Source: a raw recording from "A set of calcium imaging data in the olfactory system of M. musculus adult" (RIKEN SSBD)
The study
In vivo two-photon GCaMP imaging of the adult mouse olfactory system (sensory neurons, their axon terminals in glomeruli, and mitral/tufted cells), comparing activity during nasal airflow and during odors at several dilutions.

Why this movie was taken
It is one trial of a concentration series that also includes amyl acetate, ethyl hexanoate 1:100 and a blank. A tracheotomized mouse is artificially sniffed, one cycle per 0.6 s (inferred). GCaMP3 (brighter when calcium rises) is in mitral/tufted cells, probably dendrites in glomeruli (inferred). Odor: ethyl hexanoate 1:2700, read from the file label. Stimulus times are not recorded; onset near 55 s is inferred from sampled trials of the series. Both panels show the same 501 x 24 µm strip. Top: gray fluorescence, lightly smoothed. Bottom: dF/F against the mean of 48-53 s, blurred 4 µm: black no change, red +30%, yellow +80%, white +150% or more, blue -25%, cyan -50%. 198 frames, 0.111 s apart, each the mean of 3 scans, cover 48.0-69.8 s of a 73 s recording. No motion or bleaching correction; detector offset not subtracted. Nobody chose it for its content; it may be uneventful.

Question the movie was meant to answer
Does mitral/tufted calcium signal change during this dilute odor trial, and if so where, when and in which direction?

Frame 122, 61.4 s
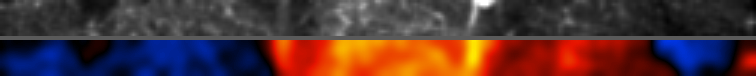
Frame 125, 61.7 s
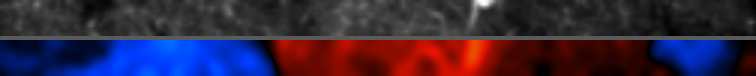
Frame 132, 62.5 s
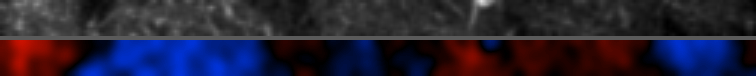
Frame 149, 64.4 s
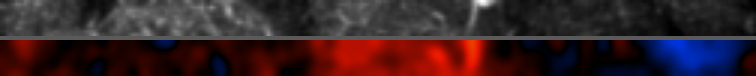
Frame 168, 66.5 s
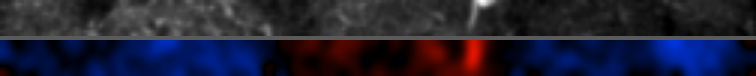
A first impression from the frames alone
Suppression deepens just as the neighbor's excitation ends, then lifts over about four sniffs. By 62.2-62.3 s the excited tufts are back at or slightly below their mean, yet the suppressed tufts reach their lowest level, almost 30% below the mean. They nearly miss the 61.9 s sniff. Troughs are still 27% below at 62.8 s, and the swing regains most of its pre-odor range by about 64.4 s. Inhibition that followed the neighbor's output directly should fade with it. Possible causes are slow (for example GABA-B-like) inhibition, reduced receptor-neuron input outlasting the odor, or a changing odor mixture during washout. The blank lacks this suppression.

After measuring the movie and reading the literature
Odor silencing briefly outlasts a neighbor's excitation
In one trial in a mouse's smell center, a spot quieted by a dilute odor dimmed a little more and nearly skipped one sniff just as a nearby excited spot switched off, then recovered over about two seconds; the extra dimming is about the size of a drop that also occurs with no odor.

Limits first. This is 1 of 1 trial, in one glomerulus of one mouse. Repeats, odor and airflow traces, focus images, input imaging and blockers are what a causal claim needs, and none exists here.

The event is in the pixels. During ethyl hexanoate 1:2700 the brightest glomerulus sits about 28% below its pre-odor mean. As the excited neighbor collapses (half-fall 61.79 s) it reaches 41% below at 62.06 s, 13 points deeper, in 30 of 30 tiles. Its swing on the 61.9 s sniff is 5 points against 36.5 +/- 1.4 before odor; full swing is back by 63.1 s and the mean is near baseline by 64.6 s.

Averaging three scans gives only 5.4 frames per sniff, but the same measure never falls below 33 before odor. The panel's subtracted black level inflates percentages and cannot create the timing; added pedestals leave the comparison below unchanged. Lateral shift is under a pixel, fine structure returns in place, and deepening persists far from the neighbor's light.

That suppression itself deepens is weaker. The blank is not flat: this glomerulus is about 8% up during the stimulus window and by 62.06 s has fallen 11.7 points, in 29 of 30 tiles. Odor minus blank leaves -1.3 points, 18 of 30 tiles negative, which is no clear change. Against this account: a single, brighter blank, assumed additivity, a brief lift at 61.3-61.6 s, no such fall in 2 of 2 amyl acetate trials, and no explanation of the weak sniff.

What remains is persistence. A far-left glomerulus, equally suppressed, is released at 61.66 s, this one at 63.44 s. I earlier took the weak 61.9 s sniff as special to this glomerulus and its neighbor; in fact 4 of 5 regions are weak there and only the far-left one rebounds. A weak breath is therefore not fully excluded.

Cause is untested. The glomerulus is suppressed at 1:2700, excited at 1:100, and at -36% in the 1:100 washout while the neighbor climbs to +91%. Washout with changing receptor input fits; so, in that washout, would inhibition by the neighbor. Glomeruli suppressed at low and excited at high concentration are published (PMC11908152), and mitral/tufted suppression usually mirrors reduced glutamate input (PMC8059884). Only the offset time course of one trial is left as new. The probable source paper could not be opened. I score it low: real, but mostly ordinary.

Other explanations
1. Slow lateral or GABA-B-like inhibition outlasting its driver. For: suppression persists 1.6 s past E's half-fall. Against: L, equally suppressed, is released within a sniff; in the 1:100 washout S falls to -36% while E rises to +91%, which fits inhibition by E there, so this cuts both ways, but for most of the 1:100 odor E is near baseline and S excited. No drugs or input imaging. About 20%.
2. Post-offset inhibition shared by several glomeruli. For: S, E, W and C all have small 61.9 s swings and L rebounds. Against: 0 of 2 amyl acetate trials show it in S; E, W and C may simply be losing odor drive. About 15%.
3. Calcium decay when one sniff is skipped. Explains a deeper trough given a skip, not the skip. Likely contributor.
4. A weak sniff at 61.9 s. For: 4 of 5 regions are small. Against: L swings 44, and the next sniff is normal in S only by 63.1 s. No airflow trace. About 10%.
5. Loss of E's scattered light. Edge only; 9-13 points remain far away. Under 10%.
6. Focus change. Opposite behavior of L and S, fine structure restored; no z images. About 5%.

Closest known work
Nearest opened: PMC11908152 (passages): mitral/tufted glomeruli in awake mice, including 92 (10%) "decreasing-increasing" ones suppressed at low and excited at high concentration. Same: S's sign change for ethyl hexanoate. Differs: the passages I read do not treat sniff-by-sniff offset timing. Left as new: only the offset time course in one trial.
PMC8059884 (opened, passages): suppressive calcium responses in mitral/tufted cells nearly always accompanied by suppressed glutamate input. Same: glomerular suppression. Differs: no offset deepening in passages read; suppression was rare under anesthesia.
PMC13116878 (opened, passages): basal glomerular activity depends partly on airflow, which permits graded decreases. Differs: no offset kinetics in passages read.
PMC3610170 (opened, passages): odor offset can seem to evoke responses through sniff changes. Differs: natural sniffing.
PMC7335155 (opened, passages): odor antagonism in sensory neurons. Differs: mixtures.
Patterson et al. 2013 PNAS (title only, a check, not opened): odor afterimage.

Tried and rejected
Identical frames: none. Lateral motion, loss of structure, spill-light gradient: insufficient. Display black level as cause of the blank cancellation: rejected, pedestals 0-20 give the same answer. Frame sampling (5.4 frames per sniff): the same measure never falls below 33 in S before odor. My own earlier claim that only S and E miss the 61.9 s sniff: withdrawn, W and C are weak too. Offset deepening as a general trait of S: 0 of 2 amyl acetate trials.
Could not be run: repeat trials, odor or airflow trace, z images, sensory-axon or glutamate imaging, GABA blockers.

